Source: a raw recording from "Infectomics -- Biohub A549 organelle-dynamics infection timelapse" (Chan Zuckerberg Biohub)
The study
Live A549 human lung adenocarcinoma cells carrying fluorescent reporters are filmed on Mantis, a combined label-free and light-sheet microscope, to follow organelles over time with and without flavivirus. With this marker: uninfected control (9 fields, one well) and dengue virus at MOI 5 (45 fields, five wells).

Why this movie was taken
It is one uninfected control field (well A2; no virus or vehicle), for comparison with the dengue wells; it was not chosen for any event. Left: fluorescence, green = TOMM20 (mitochondria), magenta = pAL40 (viral infection reporter; from general knowledge, such sensors are ER-anchored and move into the nucleus when cut by viral protease). Right: label-free phase, one plane. 67 frames, 30 min apart, 4 to 37 h after the other wells were infected; 0.227 µm per pixel. Fluorescence is a projection that may not span the whole cell depth, shown with fixed contrast and gamma 0.7; the brightest parts can saturate. No bleaching, drift or focus correction. Frame 49 is empty (black); green is missing in frames 9, 47; phase in 2, 9, 19, 26-28, 36-38, 47-48, 54-57, 61. Fields of one well may overlap.

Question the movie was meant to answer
Without virus, how do the mitochondria, the reporter's distribution, and cell shape and number behave over this period, and does anything change?

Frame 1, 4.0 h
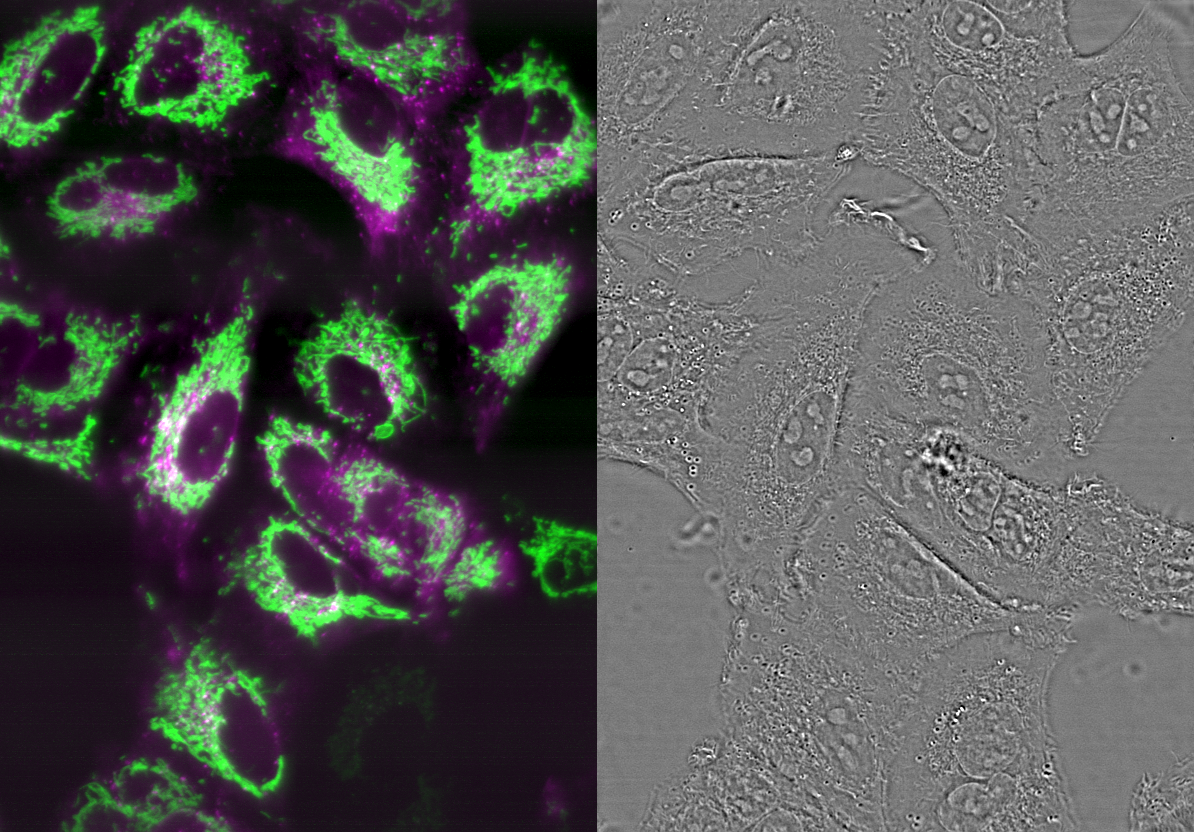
These A549 cells are a spread, adherent epithelial cancer line, and here they grow uninfected to give the baseline for the dengue wells. TOMM20 is a receptor of the outer mitochondrial membrane's import machinery, so it outlines the mitochondria, whose shape reflects the balance of fusion, fission and transport along microtubules. From general knowledge, pAL40 is probably anchored at the ER until viral protease cuts it and frees a fragment to enter the nucleus. With no protease here, it should stay cytoplasmic, so any nuclear rise would reveal background behaviour rather than infection.

At this point the cells look healthy and in interphase: they lie flat in a patchy layer with open substrate to spread into, their nuclei hold prominent nucleoli, and none is clearly rounded for division. Mitochondria form dense tubular networks packed around the nuclei, often heavier on one side, with short isolated pieces reaching the thin periphery. pAL40 fills the cytoplasm and concentrates in perinuclear patches and puncta, perhaps ER-rich regions or endolysosomes, while nuclei remain dimmer, as expected for uncut reporter. Expression differs between cells; one low in the field has barely detectable TOMM20 although phase shows it well spread, so it probably expresses little reporter rather than lacking mitochondria.

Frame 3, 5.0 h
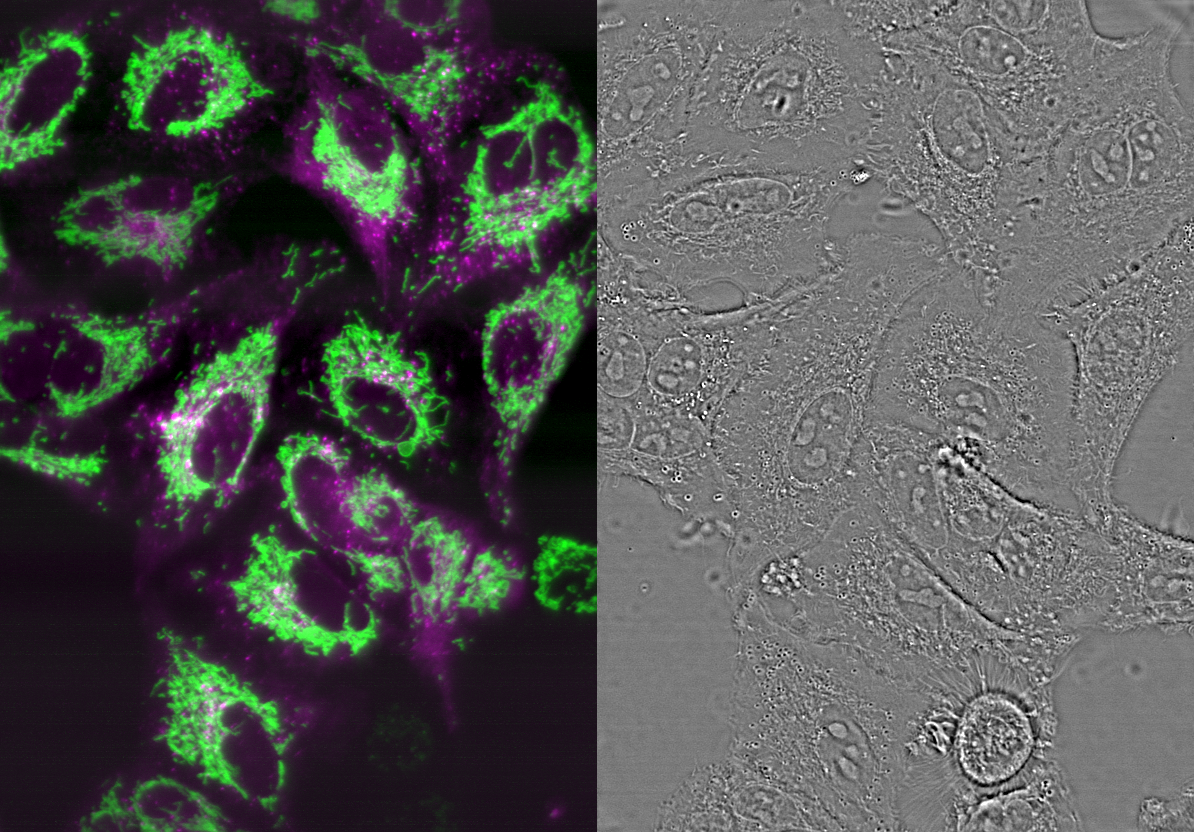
The weakly expressing TOMM20 cell low in the field has rounded up, probably to enter mitosis. Its faint mitochondria were still spread around the nucleus at 4.5 h and are now drawn into a compact patch, so most of the rounding took under 30 min. In phase it is a near-spherical body tethered by radial retraction fibres. In mitotic cells generally, Cdk1 drives loss of focal adhesions while cortical tension and osmotic pressure raise the sphere. No chromosomes are resolved and blebbed material lies alongside, so early death remains possible; division or respreading would decide.

The other cells remain spread and motile. The cell along the right-hand free edge lengthens and narrows, its mitochondria extending into its tail. Separate mitochondrial tubules become clearer in a thin lamella near the upper gap, consistent with microtubule transport outward, though a focal change could contribute. One ring-like mitochondrion at a nuclear pole persists throughout. pAL40 stays mainly cytoplasmic, with no evident nuclear rise.

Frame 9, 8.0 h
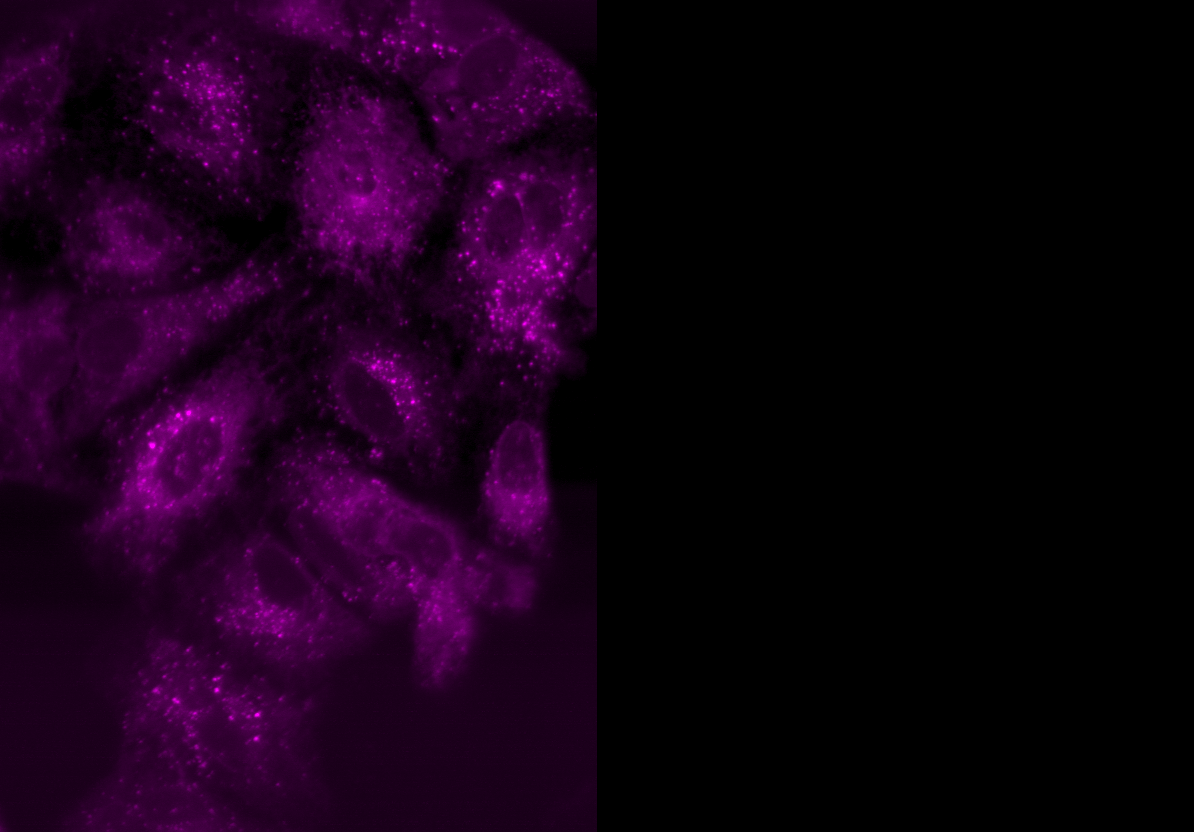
The right-edge cell has completed a division: it was spread at 5.0 h, near-spherical at 5.5 h and two separate daughters by 6.0 h, so rounding and cleavage took about an hour. At the rounded stage its TOMM20 network had become short pieces around a clear centre, probably reflecting the Cdk1-driven, Drp1-mediated fission known from other mitotic cells, which lets mitochondria be shared out. Both daughters inherited mitochondria and flattened again, so the narrowing I attributed to motility was perhaps early mitotic retraction. The weakly expressing cell had also split into two respreading bodies by 5.5 h, which favours division over death.

Neighbouring networks stay tubular and perinuclear through 7.5 h. At 8.0 h TOMM20 and phase were not recorded. pAL40 remains punctate and mostly excluded from nuclei, including in the lower right-edge daughter. One upper cell now looks round with a poorly defined nucleus; mitotic entry would explain it, as would defocus.

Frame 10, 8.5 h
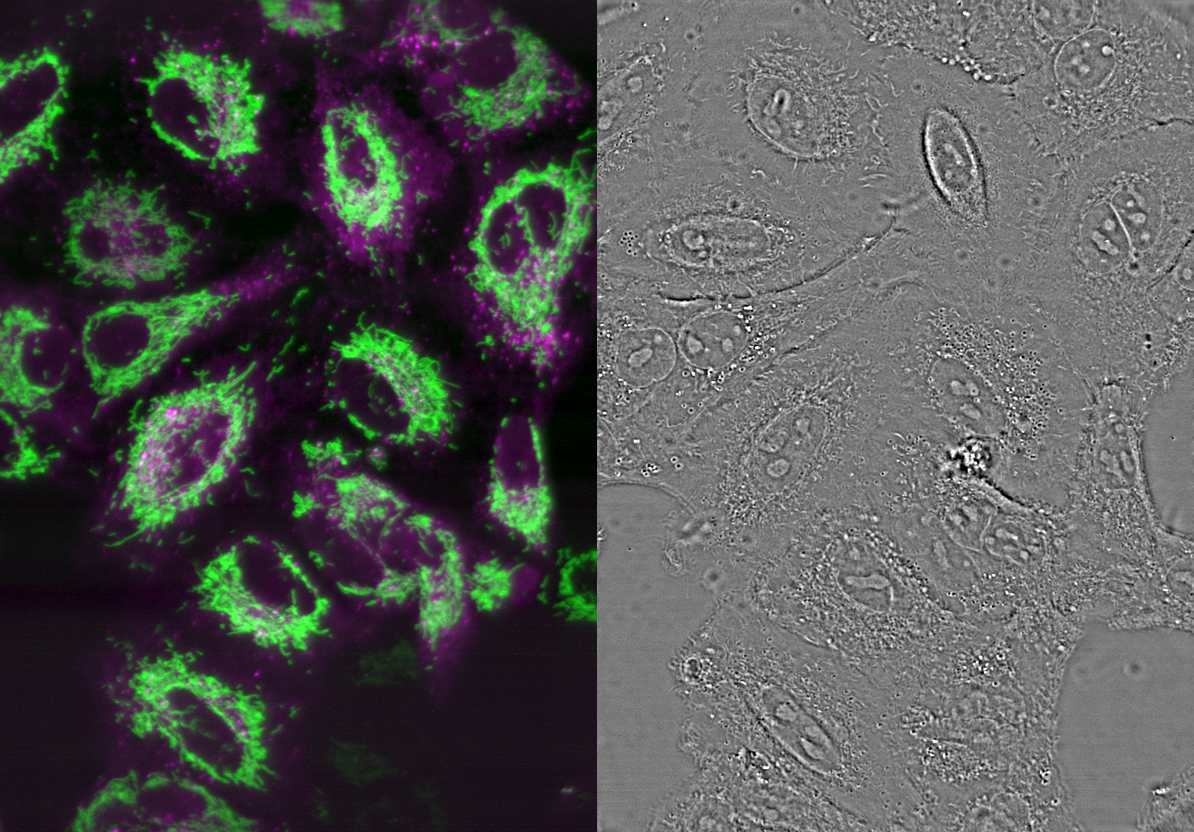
The upper cell I flagged as possibly mitotic has not rounded up. With TOMM20 and phase back, its mitochondria still encircle an elongated nuclear space, while phase shows a raised, sharply bounded spindle containing nucleolus-like bodies. pAL40 extends well beyond that spindle, so the cell has probably thickened its centre while keeping thin cytoplasm around it. Early mitotic retraction remains possible, but the intact-looking nucleus argues against prometaphase or later.

Low in the field, two faint TOMM20 patches now lie over flat, granular cytoplasm, so the weakly expressing cell's probable daughters have respread and remain low expressers, strengthening the case for division. The lower right-edge daughter, still in view, has its mitochondria gathered at one nuclear pole.

Elsewhere, networks stay tubular, with ring-like mitochondria in the central cell. pAL40 remains punctate and largely extranuclear; in the left-central cell, mitochondria also overlap the nucleus, so the apparent nuclear pAL40 there is probably overlying cytoplasm. Its dimmer diffuse signal is perhaps a focus or projection difference.

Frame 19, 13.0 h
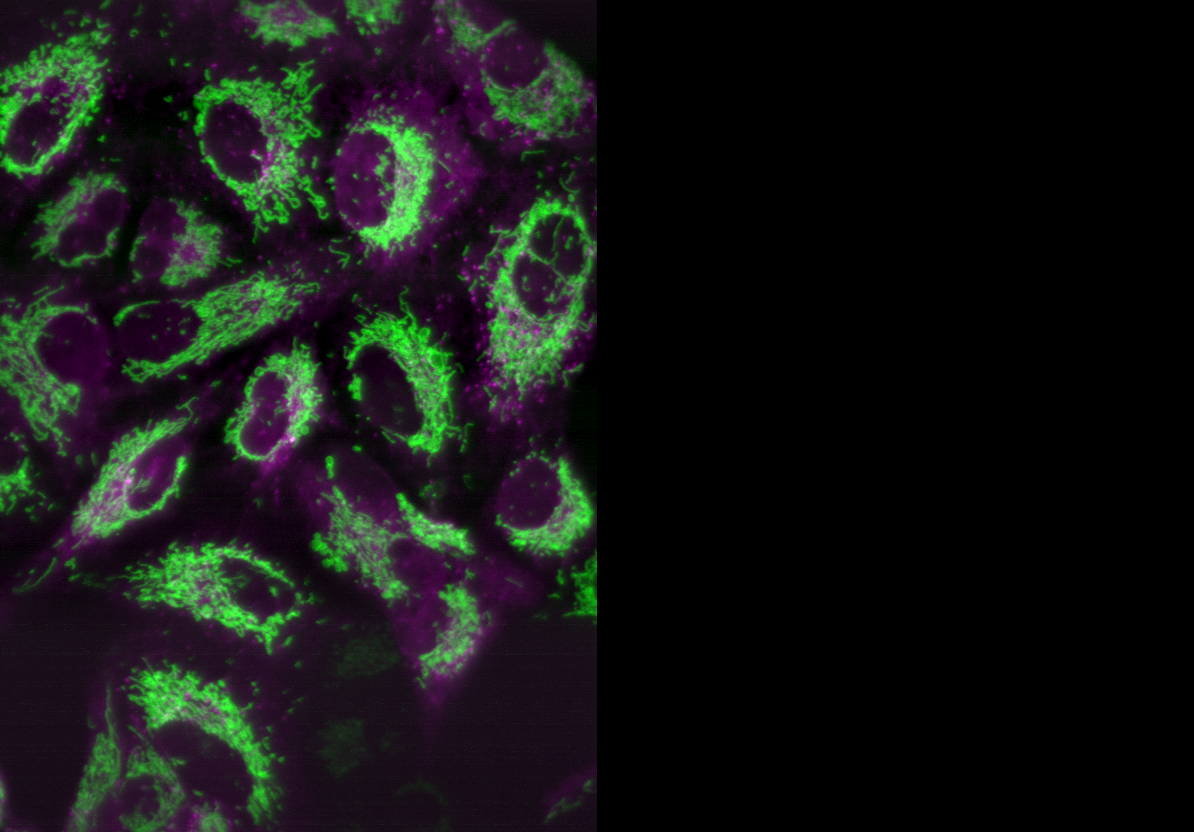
Two neighbours, the left-central cell and the weaker TOMM20 expresser above it, divided almost together. Both were spread at 11.0 h, retracted with sharp, bright phase borders at 11.5 h (the upper one tethered by retraction fibres) and two daughters each by 12.0 h. The left-central cell's mitochondria had become short pieces around a central clearing, as in the right-edge division, and its daughters show perinuclear networks again by 13.0 h. Fission for partitioning followed by refusion probably explains this.

The upper spindle-shaped cell has not divided in this interval. Its raised centre flattened between 11.0 and 12.0 h, exposing a broad nucleus with mitochondria gathered along one side, so the earlier spindle was probably not mitotic retraction.

Faint diffuse pAL40 now overlies several nuclei, including those of new daughters, the lower right-edge daughter and this flattened cell. Soluble reporter enclosed as nuclei re-form might contribute in daughters, but not in the undivided cell, where overlying cytoplasm or altered geometry may contribute. Without virus, such signal is baseline rather than viral cleavage.

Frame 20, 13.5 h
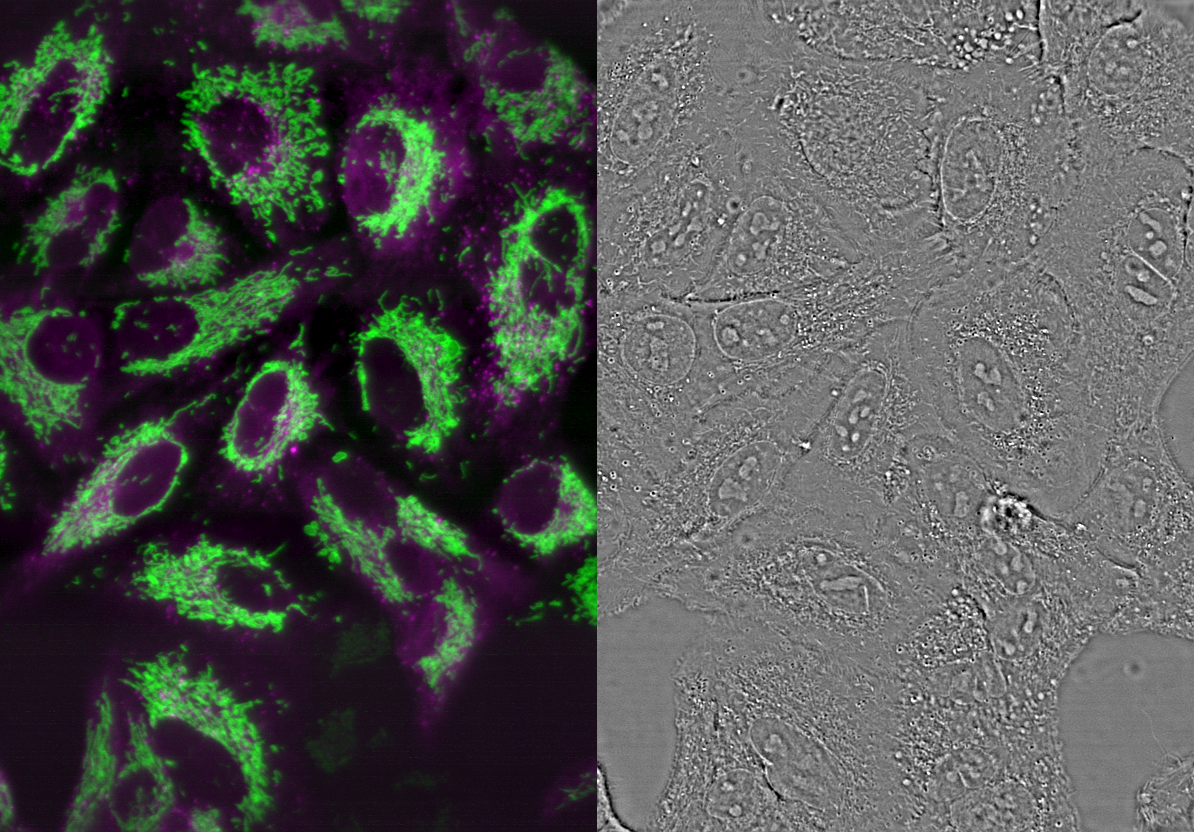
The cells are in interphase growth after the paired divisions, and phase, back this frame, shows the recent daughters fully flattened, with smooth nuclear outlines and several nucleoli each. Nuclei and nucleoli have therefore re-formed within about 1.5 h of cleavage, while the daughters' mitochondria remain tubular and perinuclear.

The upper cell left of the flattened one differs from its neighbours: its mitochondria are now more separated, short and looped, with pAL40 puncta over the nuclear area, and phase shows dense granules with no clear nucleoli. Early prophase could explain this, but so could a plane passing through cytoplasm above the nucleus; it has not rounded.

Diffuse pAL40 over the central cell's nucleus has faded and it weakens in one left-central daughter, yet in the flattened cell the nuclear area is about as bright as the cytoplasm beside it. Changes this fast favour overlying cytoplasm or focus over stable nuclear accumulation. The compact blebbed body lying below the central cell, present since 4.0 h, carries no distinct TOMM20 network and is probably dead-cell debris; nearby cells still look healthy.

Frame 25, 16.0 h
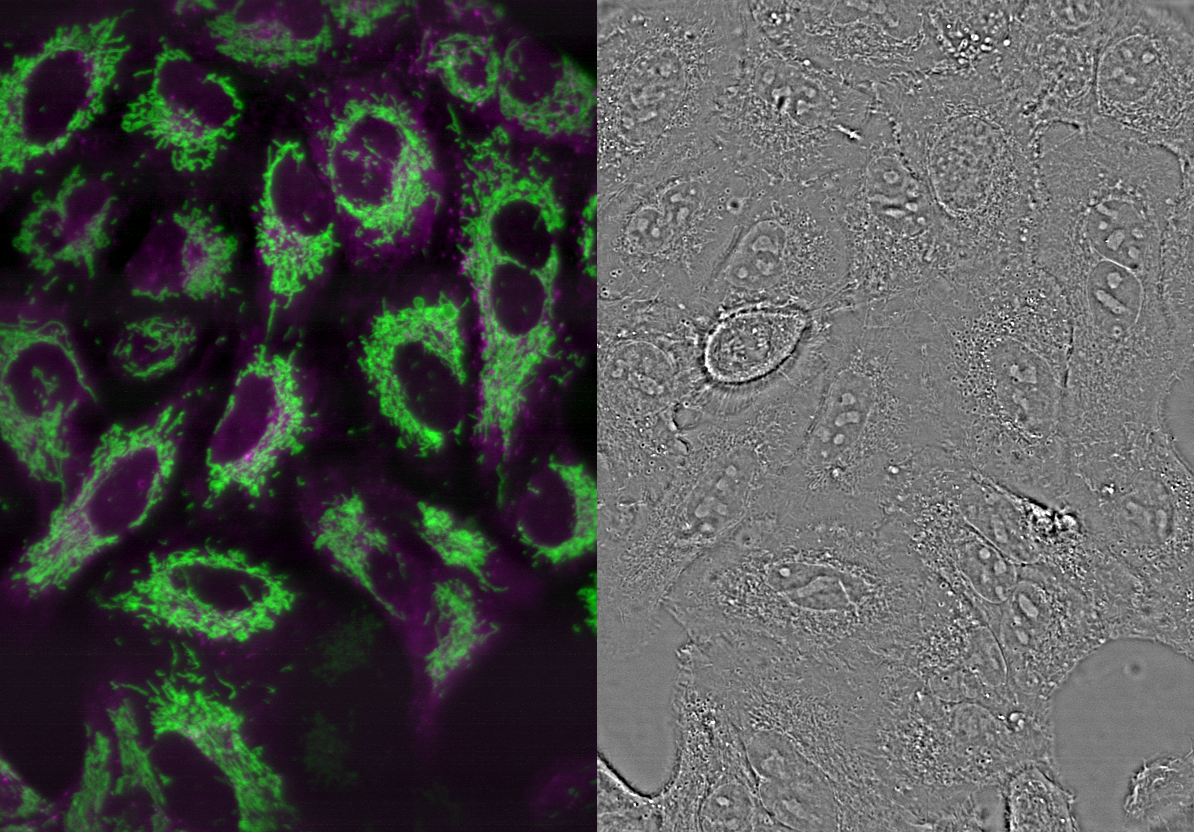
The population is still cycling: the cell I suspected of early prophase did divide. It was near-spherical with retraction fibres at 14.0 h, its mitochondria short pieces around a clearing, and two daughters were present by 14.5 h. The missing nucleoli at 13.5 h were therefore probably an early mitotic sign rather than a plane effect. By 16.0 h the daughters show nucleoli and tubular networks; the lower one has drawn its mitochondria to one nuclear pole, with a thin mitochondrial strand reaching toward the left-central cell's upper daughter.

The tailed cell at left shortened by 15.5 h and has now rounded, probably entering mitosis. Its TOMM20 is reduced to sparse fragments, perhaps because much of the taller cell lies outside the projected depth. Another cell at the lower edge rounded by 15.0 h, and one at the top right margin retracted at 14.0 h and flattened with a small granular nucleus by 14.5 h, a likely division; both outcomes are cut off.

The flattened cell has spread mitochondria around and over its nucleus without rounding. pAL40 shows no lasting, population-wide nuclear rise.

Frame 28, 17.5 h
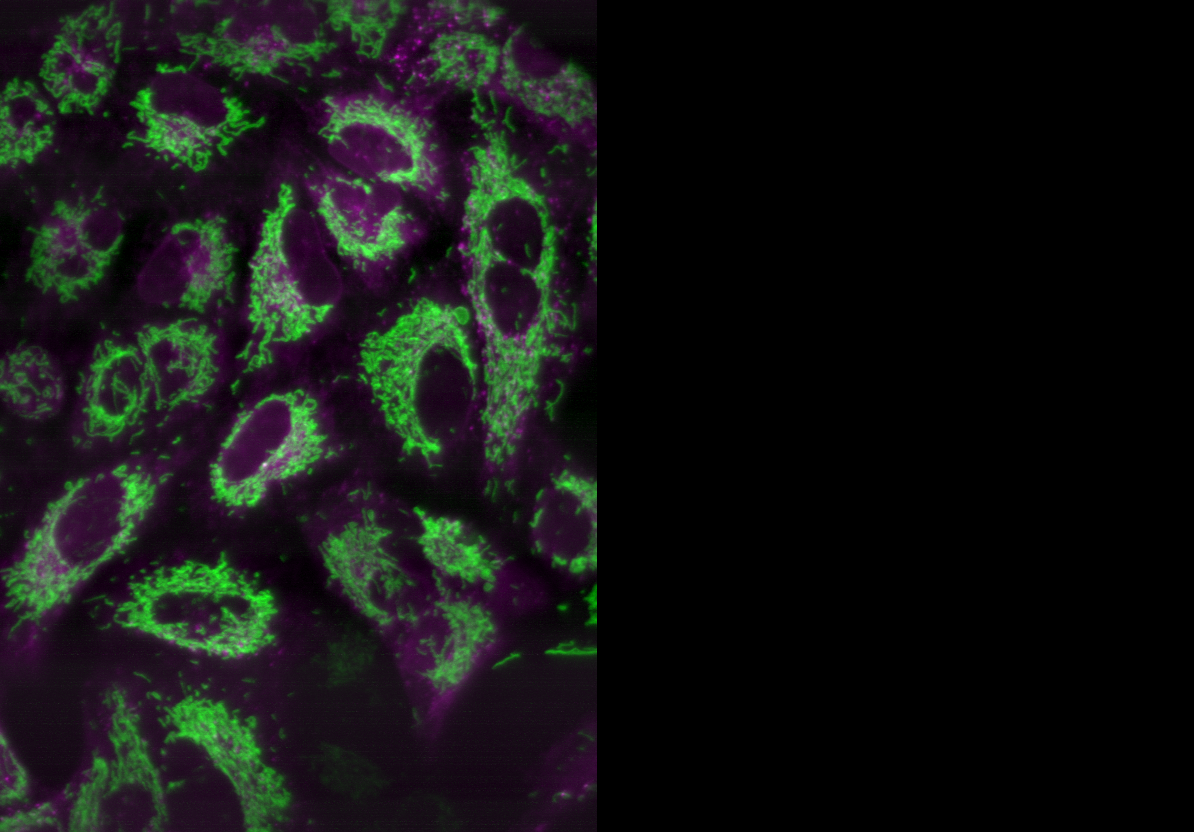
Uninfected A549 cells continue proliferating, with three more divisions. The tailed cell at left, rounded at 16.0 h, had become two bodies by 16.5 h. By 17.5 h its daughters have long perinuclear tubules again, consistent with refusion after mitotic fission. The flattened upper cell was spread at 16.0 h, compact at 16.5 h and two daughters by 17.0 h. Its mottled 16.0 h nucleus, lacking the large nucleoli of its neighbours, was probably in prophase.

The upper-left cell followed, its mitochondria becoming short pieces around a clearing at 17.0 h and separating into two bodies by 17.5 h. The left-edge cell has now contracted, with mitochondria reduced to a compact cluster of fragments; mitotic entry is likely, but phase is missing.

Diffuse pAL40 lies over the flattened cell's daughter nuclei at about 0.6 of the level in their own bright cytoplasm. This lineage carries more reporter than its neighbours, so overlying cytoplasm in still-thick cells, or soluble reporter enclosed as nuclei re-formed, would suffice without cleavage. Most non-dividing neighbours keep tubular networks and show no clear nuclear rise.

